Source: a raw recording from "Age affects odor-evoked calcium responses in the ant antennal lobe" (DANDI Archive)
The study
The authors image calcium in the antennal lobe of living clonal raider ants (Ooceraea biroi) given five general odorants, two alarm pheromones or paraffin oil solvent, and ask whether odour coding differs between young, nurse-like ants (about two weeks) and older, forager-like ants (about two months).

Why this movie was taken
It is one recording of many, a solvent control in a 20-day-old worker of clonal line B (ie1-DsRed, ObirOrco-QF2, 15xQUAS-GCaMP6s). GCaMP6s reports calcium in Orco-positive olfactory sensory axons in the glomeruli. Right antennal lobe; up is lateral, right is anterior, though the picture may be rotated or mirrored. Top row: mean of 4 planes 25-70 µm deep; bottom row: mean of 4 planes 85-130 µm deep. Left: fluorescence; right: change from the mean of the first 3 volumes (dark grey none, brighter a rise, black a fall). 40 volumes, 1.21 s apart, 0 to 47.18 s; paraffin oil triggered from 2.4 to 7.4 s. Pixels 0.385 µm. Only 8 of 33 planes are used, so some glomeruli are missed. Planes are aligned in x and y only: depth shifts can cause flicker or bright and dark mottling, and bleaching can cause slow dimming.

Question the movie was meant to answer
Does glomerular calcium change when solvent alone is delivered, and if so where and when?

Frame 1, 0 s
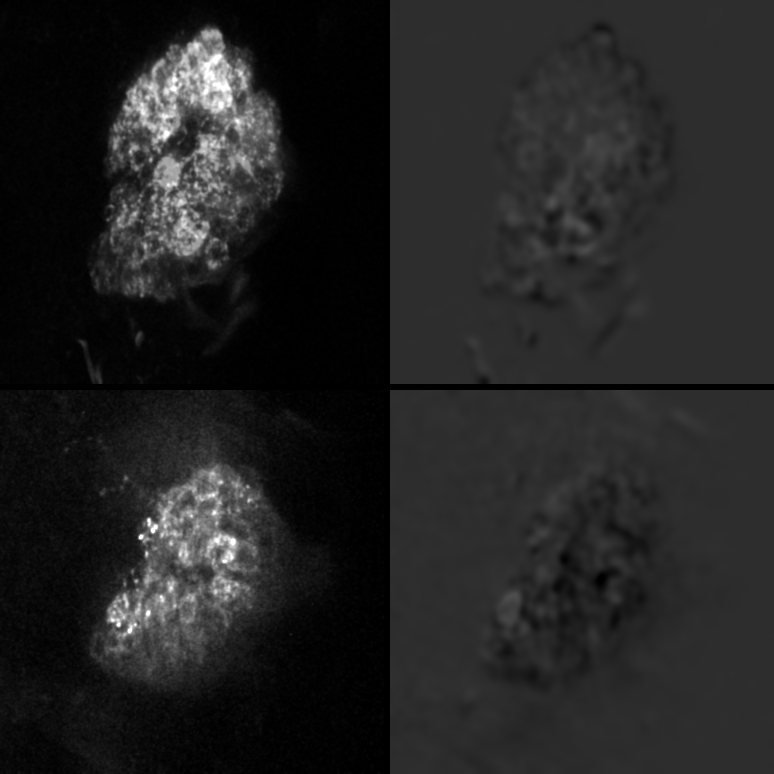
The antennal lobe is the ant's first olfactory relay: axons of Orco-positive sensory neurons enter from the antenna and end in glomeruli, where they contact projection neurons and local interneurons, both unlabelled here. In insects generally, neurons sharing a receptor converge on the same glomerulus, and clonal raider ants have about 500. When an odorant opens the receptor-Orco channel, the neuron spikes and calcium enters its terminals, so GCaMP6s brightens there. It reports sensory input, not the lobe's output. Paraffin oil should be a weak stimulus, but its delivery could still excite some neurons through trace volatiles or a change in airflow; in honeybees, clean air alone activates many glomeruli (PMC8691435).

No solvent has been delivered yet, so the lobe is at rest. Terminals pack both depth ranges with rounded, often ring-like glomeruli; their unequal brightness may reflect axon density and GCaMP level as much as resting calcium. The superficial lobe sits near baseline, while the deep lobe is on average about 4% below it. One deep glomerulus at the posterior-medial edge instead stands about 9% above its own three-volume mean across a compact, glomerulus-shaped area. Spontaneous sensory firing could do this, but so could a small difference in depth, which fine mottling elsewhere also suggests; one volume cannot separate them. It cannot be a solvent response.

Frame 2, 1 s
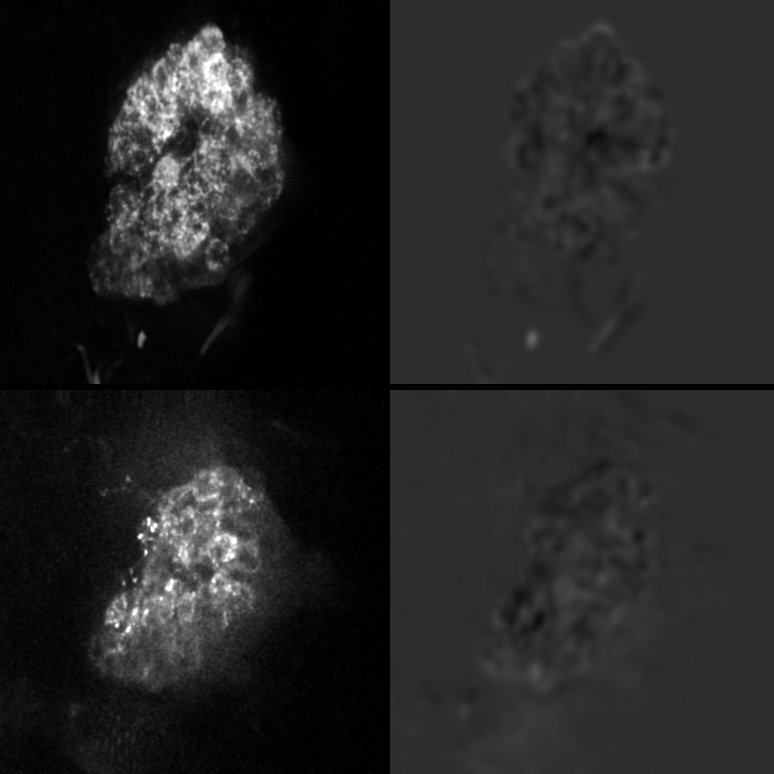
The lobe is still at rest before solvent, and no glomerulus shows a convincing rise in sensory input. The deep posterior-medial glomerulus goes from about 9% above to 6% below its three-volume mean, even as the deep lobe as a whole brightens by about 4%. A brief spontaneous burst could fade this way, since a small GCaMP6s signal can decay substantially in about a second. But the dips are patchy and not confined to the glomerulus, so a small depth shift is at least as likely.

Movement is supported elsewhere: thin processes and a small bright body outside the superficial lobe change in sharpness and brightness, while the lobe's lateral tip gains a thin bright rim instead of a filled glomerulus. In the deep lobe a small spot on the medial rim rises by about 16%. Probably the brain is shifting slightly, as haemolymph pumping and muscle activity can cause in live insects. These pre-solvent swings set the noise level that any solvent response must exceed.

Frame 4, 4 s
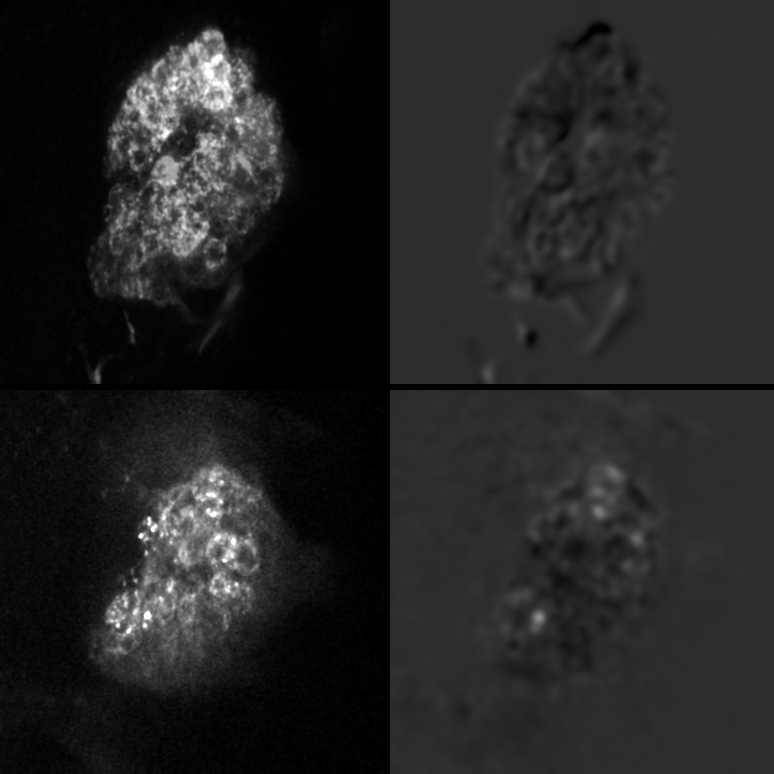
The antennal lobe shows its first clear local changes just after the solvent trigger, but no glomerulus yet shows a clear rise in sensory input. In the superficial lobe the lateral tip pulls inward, leaving a fall of about 20 to 30% along its edge. Outside the lobe, the small bright body has gone and a thin process has come into view. Axons do not rearrange in about two seconds, so tissue movement explains this better than calcium. Most glomeruli keep their outlines between the last two volumes, so this is a slight shift, like those before the trigger.

In the deep lobe, small spots brighten near the lateral end and beside the posterior-medial glomerulus, by about 45 to 55% at their peaks, while the centre dims. These rises are punctate and interleaved with falls, as when different axon terminals enter the focal planes; a receptor-specific response should usually brighten a whole glomerulus. The posterior-medial spot was already raised in the volume at trigger onset, too early for delivered solvent. The lateral group is new. It could be an early response, but in this ant's ethylpyrazine recording the responding glomerulus showed almost nothing at this time, so it would need to persist and fill a glomerulus to convince me.

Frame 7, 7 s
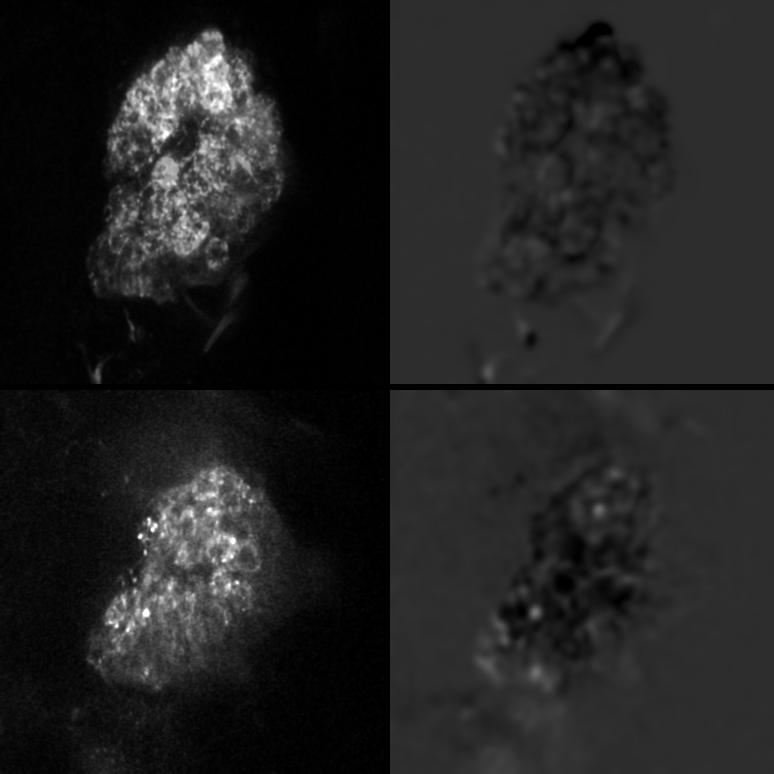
The antennal lobe is still moving through the focal planes near the end of solvent delivery, and no glomerulus shows a convincing rise in sensory input. Around 5 s the deep posterior-edge terminals dropped by about a quarter and recovered in the next volume, while a thin process outside the superficial lobe vanished and returned. The superficial lateral tip did the opposite, almost recovering at 5 s and falling again. This shared timing across two depths favours a brief tissue displacement over a calcium change.

The lobe then settled differently: deep central glomeruli dimmed, the medial rim brightened, and faint signal rose beyond the lobe where no glomeruli are resolved. Terminals probably moved out of focus centrally and into focus medially. Odour-evoked suppression of firing or GABAergic presynaptic inhibition could lower axonal calcium, but would not readily explain the signal outside the lobe.

Of the lateral group I flagged as a possible response, mainly one spot persists. It strengthens at 5 s, then falls to about half, and never fills a glomerulus. When this same ant was given ethylpyrazine, a whole deep glomerulus began to fill only at about 7 s, so this spot is early as well as small. A small response hidden by motion remains possible.

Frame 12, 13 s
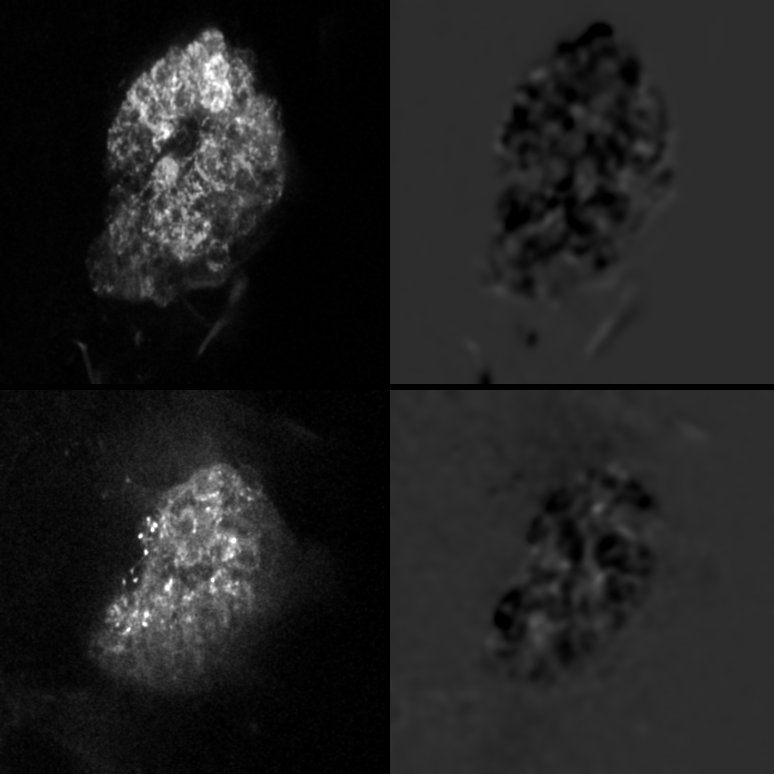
This is the interval in which a response should stand out, yet no glomerulus shows a clear, sustained rise in sensory input while the lobe keeps shifting. In this ant's ethylpyrazine recording, one deep glomerulus of about 70 µm² had risen by half at 8.5 s and by about three quarters by 11 s. Here the largest rises are puncta of about 10 µm² or less. An input as weak as the one this ant gave to ethanol, about 35% over a small patch, would be hard to tell from them.

Superficial glomeruli look patchily dimmer at 8 s, closer to baseline at 10 s, dimmer at 11 s, partly recovered at 12 s and dimmer again at 13 s. The deep posterior-medial glomerulus drops, recovers and drops again, then stays low, while a process outside the lobe swings from above to below baseline. Back-and-forth movement with a net depth drift explains these reversals best. The lobe-wide average is now about 10% down, as in the odour recordings at this time, so bleaching probably adds to it. Inhibition or reduced firing after solvent could lower terminal calcium, but would not readily alter structures outside the lobe.

The deep medial rise fades, as expected if it was positional. The lateral spot survives past offset, looks broader at 10 s, then weakens by 12 to 13 s. It was already strong by 5 s, which fits movement better than a solvent response.

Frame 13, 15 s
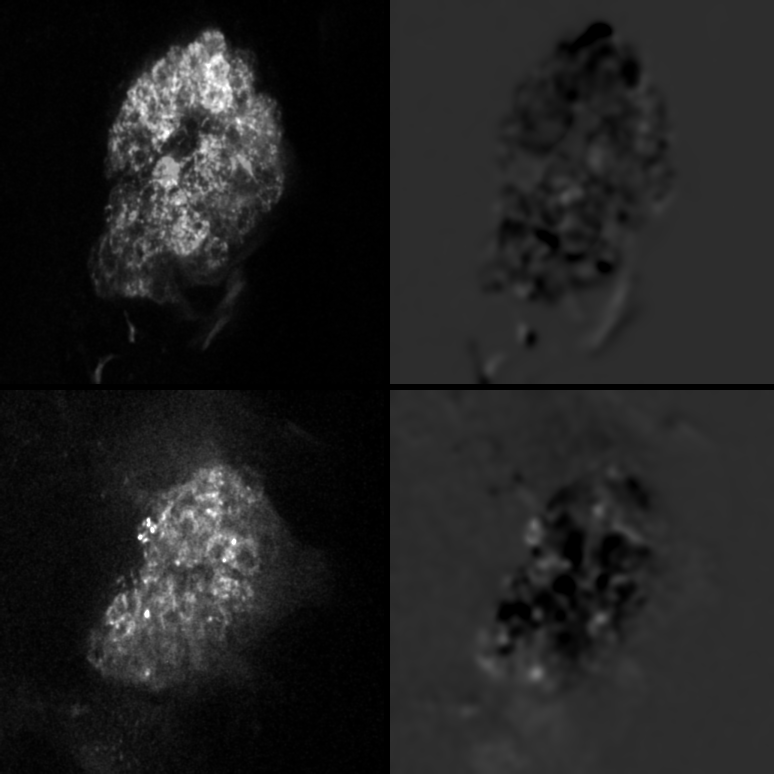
The antennal lobe moves again within about one volume, roughly 7 s after solvent ends, and no glomerulus shows a rise in sensory input that can be separated from that movement. Many superficial glomeruli return toward baseline while deep central terminals and the posterior-medial glomerulus dim further. The deep posterior-edge puncta, until now below baseline, jump to about 20% above it. The medial rim and faint signal beyond it brighten at the same moment, much as near 7 s, so the tissue has probably returned toward a similar position. Short processes appearing medial to the superficial lobe, and the long process beside them changing course, also favour displacement. Receptor-driven input or presynaptic inhibition would not readily move structures outside the lobe.

A small patch of superficial central terminals rises slightly, but it is new, weak and late, so the same shift is the likelier cause. The deep lateral spot is still there and still smaller than a glomerulus. Its persistence does not by itself argue against a response, since ethylpyrazine kept a glomerulus of this ant bright for at least 40 s. Its early start and its swings with position do.

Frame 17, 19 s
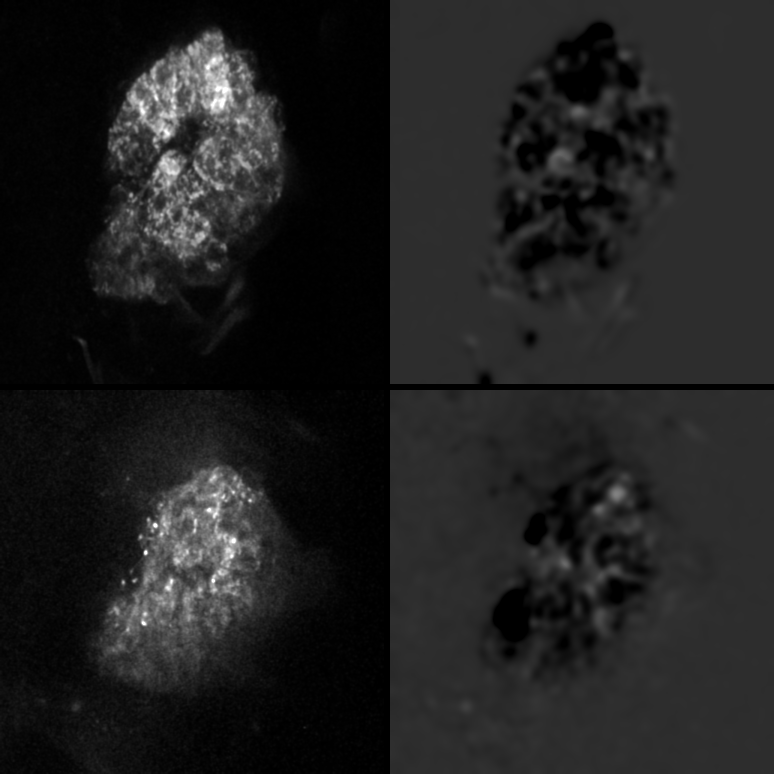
The antennal lobe is swinging between depth positions and ends the interval with a large displacement, about 12 s after solvent ended. The deep medial rim and its bright spot rise at 15 s, vanish at 16 to 17 s, return at 18 s and vanish again. Such repeated exchange fits tissue moving back and forth better than renewed receptor input.

At 19 s many superficial glomeruli fall below baseline, while in the deep lobe the posterior-medial glomerulus loses its ring of terminals and the posterior-edge cluster gives way to scattered puncta. Short processes outside the superficial lobe are also replaced by a longer one. Reduced sensory firing could dim terminals, but would not readily change this anatomy.

Two compact rises deserve caution. A rounded superficial central glomerulus rises at 17 and 19 s but not at 18 s, so it follows the shifts. A deep lateral spot strengthens from 18 s beside the earlier one, probably as different terminals enter focus. Neither is a convincing solvent response.

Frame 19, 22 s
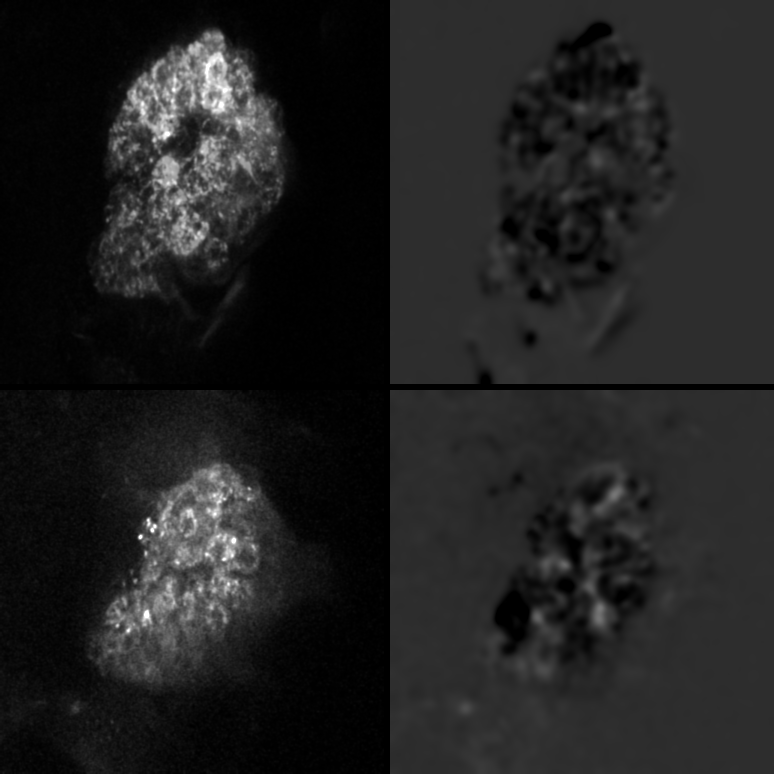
The antennal lobe partly recovers from the 19 s displacement, about 14 s after solvent ended, without a convincing rise in sensory input. By 21 s superficial glomeruli move back together toward baseline but stay about 10% below it on average. The rounded central one loses most of its rise by 21 s and the rest by 22 s, supporting my view that it was positional. A rounded superficial glomerulus toward the medial side stands out by 22 s yet is not above its own baseline, so its brightness need not mean activity.

In the deep lobe, a posterior-medial ring of terminals reappears but stays about a third below baseline, while the posterior-edge deficit breaks up only at 22 s. The medial rim rises weakly. At 22 s a long process outside the superficial lobe vanishes, showing that the tissue is still shifting.

The newer deep lateral spot stays about 40% up at 21 s and becomes part of an arc around a darker centre at 22 s. That probably marks a ring-shaped glomerulus entering focus; late receptor input is possible but less likely.

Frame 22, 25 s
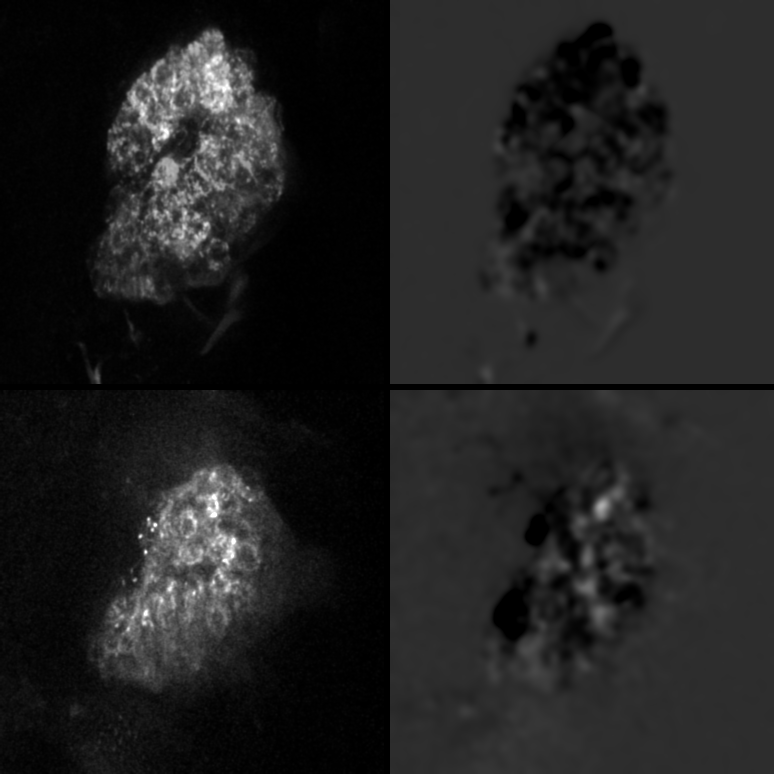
The strongest rise of the recording so far appears at 24 s, in the deep lateral arc, while the antennal lobe is still rocking through depth about 16 to 18 s after solvent ended. The patch goes from about 20% to over 60% above baseline in one volume, along a bar and curved wall of terminals covering some 40 to 55 µm², nearly the area of a small glomerulus. It keeps that outline at 25 s as its lateral arm fades. The deep lobe changes more than usual in that same volume and a neighbouring ring of terminals loses and regains its outline, so terminals coming into focus could explain the jump. Spontaneous or late input could too. Solvent explains it poorly, because odour responses in this ant had begun by about 7 to 10 s.

Elsewhere no glomerulus shows a sustained rise. Superficial terminals dim broadly at 23 s, move back toward baseline at 24 s and dim again at 25 s. One rounded central glomerulus rises faintly at 22 and 24 s, while a more posterior neighbour rises only at 23 s. That alternation, with processes medial to the lobe going from below to above baseline, fits two recurring tissue positions better than receptor-driven firing. The deep posterior-edge deficit returns at 23 s, and the posterior-medial glomerulus stays low.

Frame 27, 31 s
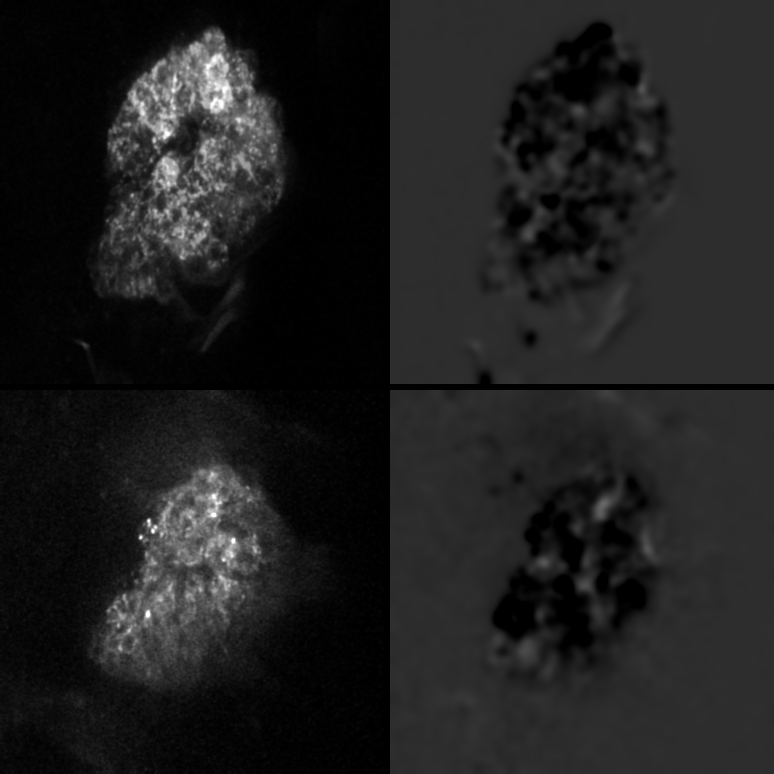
The antennal lobe keeps rocking through depth until about 24 s after solvent ended, and only the deep lateral patch stays clearly raised. Superficial terminals move back toward baseline at 27 s, dim at 28 s, partly recover at 29 s and dim again. Outside that lobe, one process drops below baseline at 28 s and a small bright body shows only at 30 s, so tissue is being displaced.

In the deep lobe, the posterior-edge deficit fragments at 27 s, consolidates from 28 to 30 s and fragments again at 31 s. A central posterior patch narrows to a punctum and broadens again on the same schedule, as expected if the lobe revisits similar positions. By 31 s a posterior-medial ring of terminals is sharper, while central terminals dim further and a narrow strip rises along the anterior edge; a displaced border would do this, and bleaching may add to the dimming.

The lateral patch holds at about 50% above baseline to 28 s, is near 40% at 29 to 30 s and falls to about a quarter by 31 s, keeping its outline while its surroundings swing. That steadiness makes spontaneous or late input harder to exclude. Terminals carried into focus by slow drift could also do it, and nothing ties it to the solvent.

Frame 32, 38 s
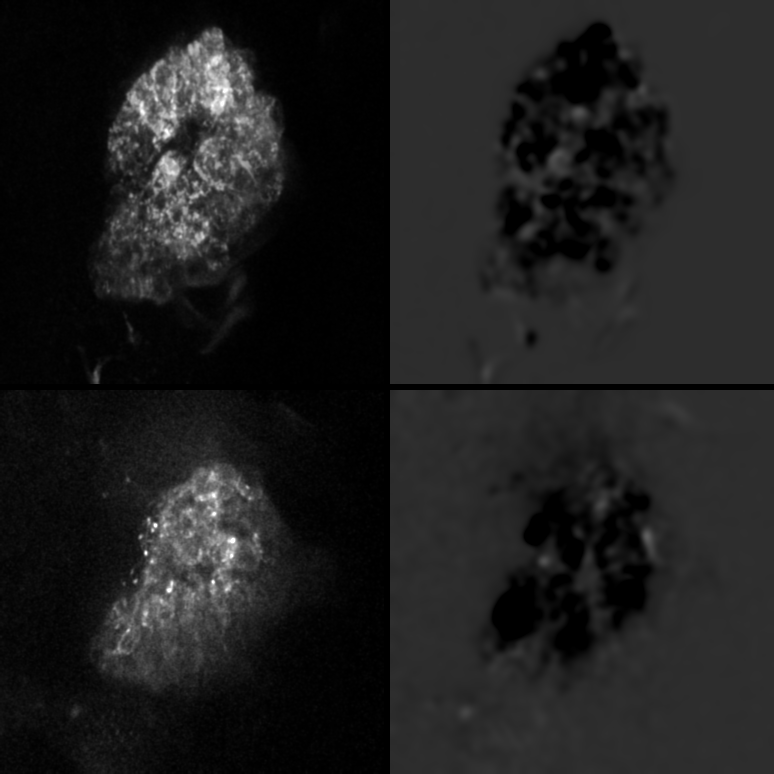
The antennal lobe keeps rocking, and about 30 s after solvent ended no glomerulus shows a sustained rise in sensory input. Superficial terminals dim from 33 to 35 s, move back toward baseline at 36 s and dim again by 38 s. Deep posterior-edge puncta spread along the border at 34 to 35 s, regroup at 36 s and spread again, so both depths seem to revisit a similar position at 36 s. Processes posterior-medial to the superficial lobe come back into view from 35 s, as they have before.

What does not reverse is the deep posterior-medial glomerulus, already a broad deficit at several earlier positions. It fills in again and now stays low throughout, at roughly 40 to 50% below its start, so the lobe has probably also drifted in depth. Lobe-wide dimming of about 15% is close to what other recordings show by this time and is probably mostly bleaching. The medial rim rises at 35 to 36 s and vanishes by 38 s, as in earlier swings.

The deep lateral rise shrinks to a faint remnant, either as its terminals leave focus or as spontaneous input fades. A strip along the anterior edge stays raised, more like a displaced border than a responding glomerulus.

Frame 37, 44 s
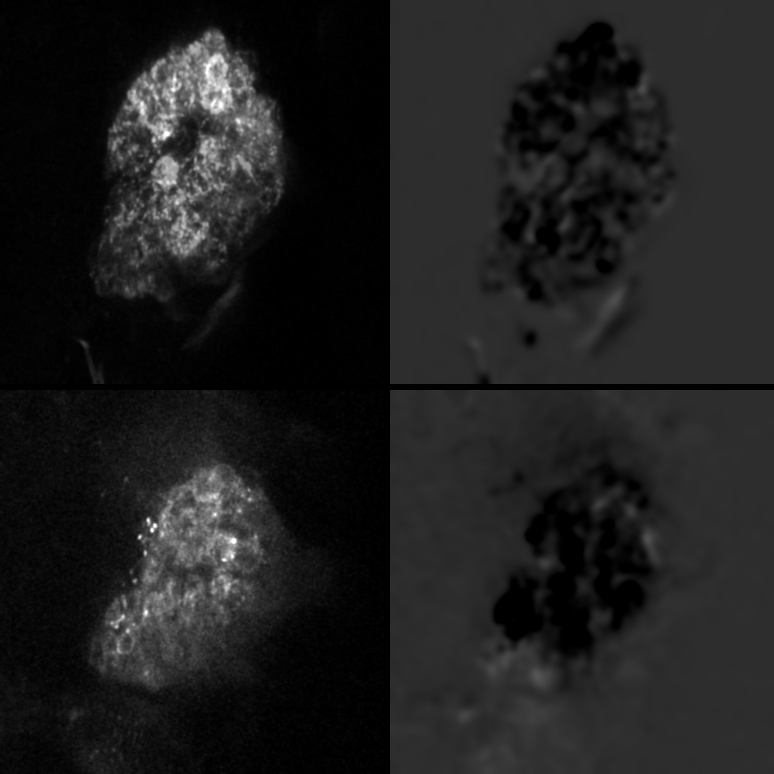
The antennal lobe keeps rocking while staying displaced from its start, and about 36 s after solvent ended no glomerulus shows a sustained rise in sensory input. Superficial terminals move slightly toward baseline at 39 to 40 s, dim at 41 s and partly recover by 42 to 44 s, but stay about 15% below it throughout. A posterior-medial process outside the lobe switches between above and below baseline, so the tissue is still moving both ways. The process nearer the lobe's medial edge stays raised from 39 s and changes from a branching to a single course by 44 s, which fits displacement.

In the deep lobe, the medial rim rises at 39 s, dips at 40 s and stays up longer than in earlier swings. By 44 s faint signal also spreads beyond the lobe, so tissue entering focus is likelier than late receptor input. Central terminals fall further and the posterior-medial deficit persists; displacement probably deepens a slow bleaching loss. The deep lateral patch is faintly visible at 39 s without holding, while the anterior strip comes and goes, still more like a displaced border than a responding glomerulus.

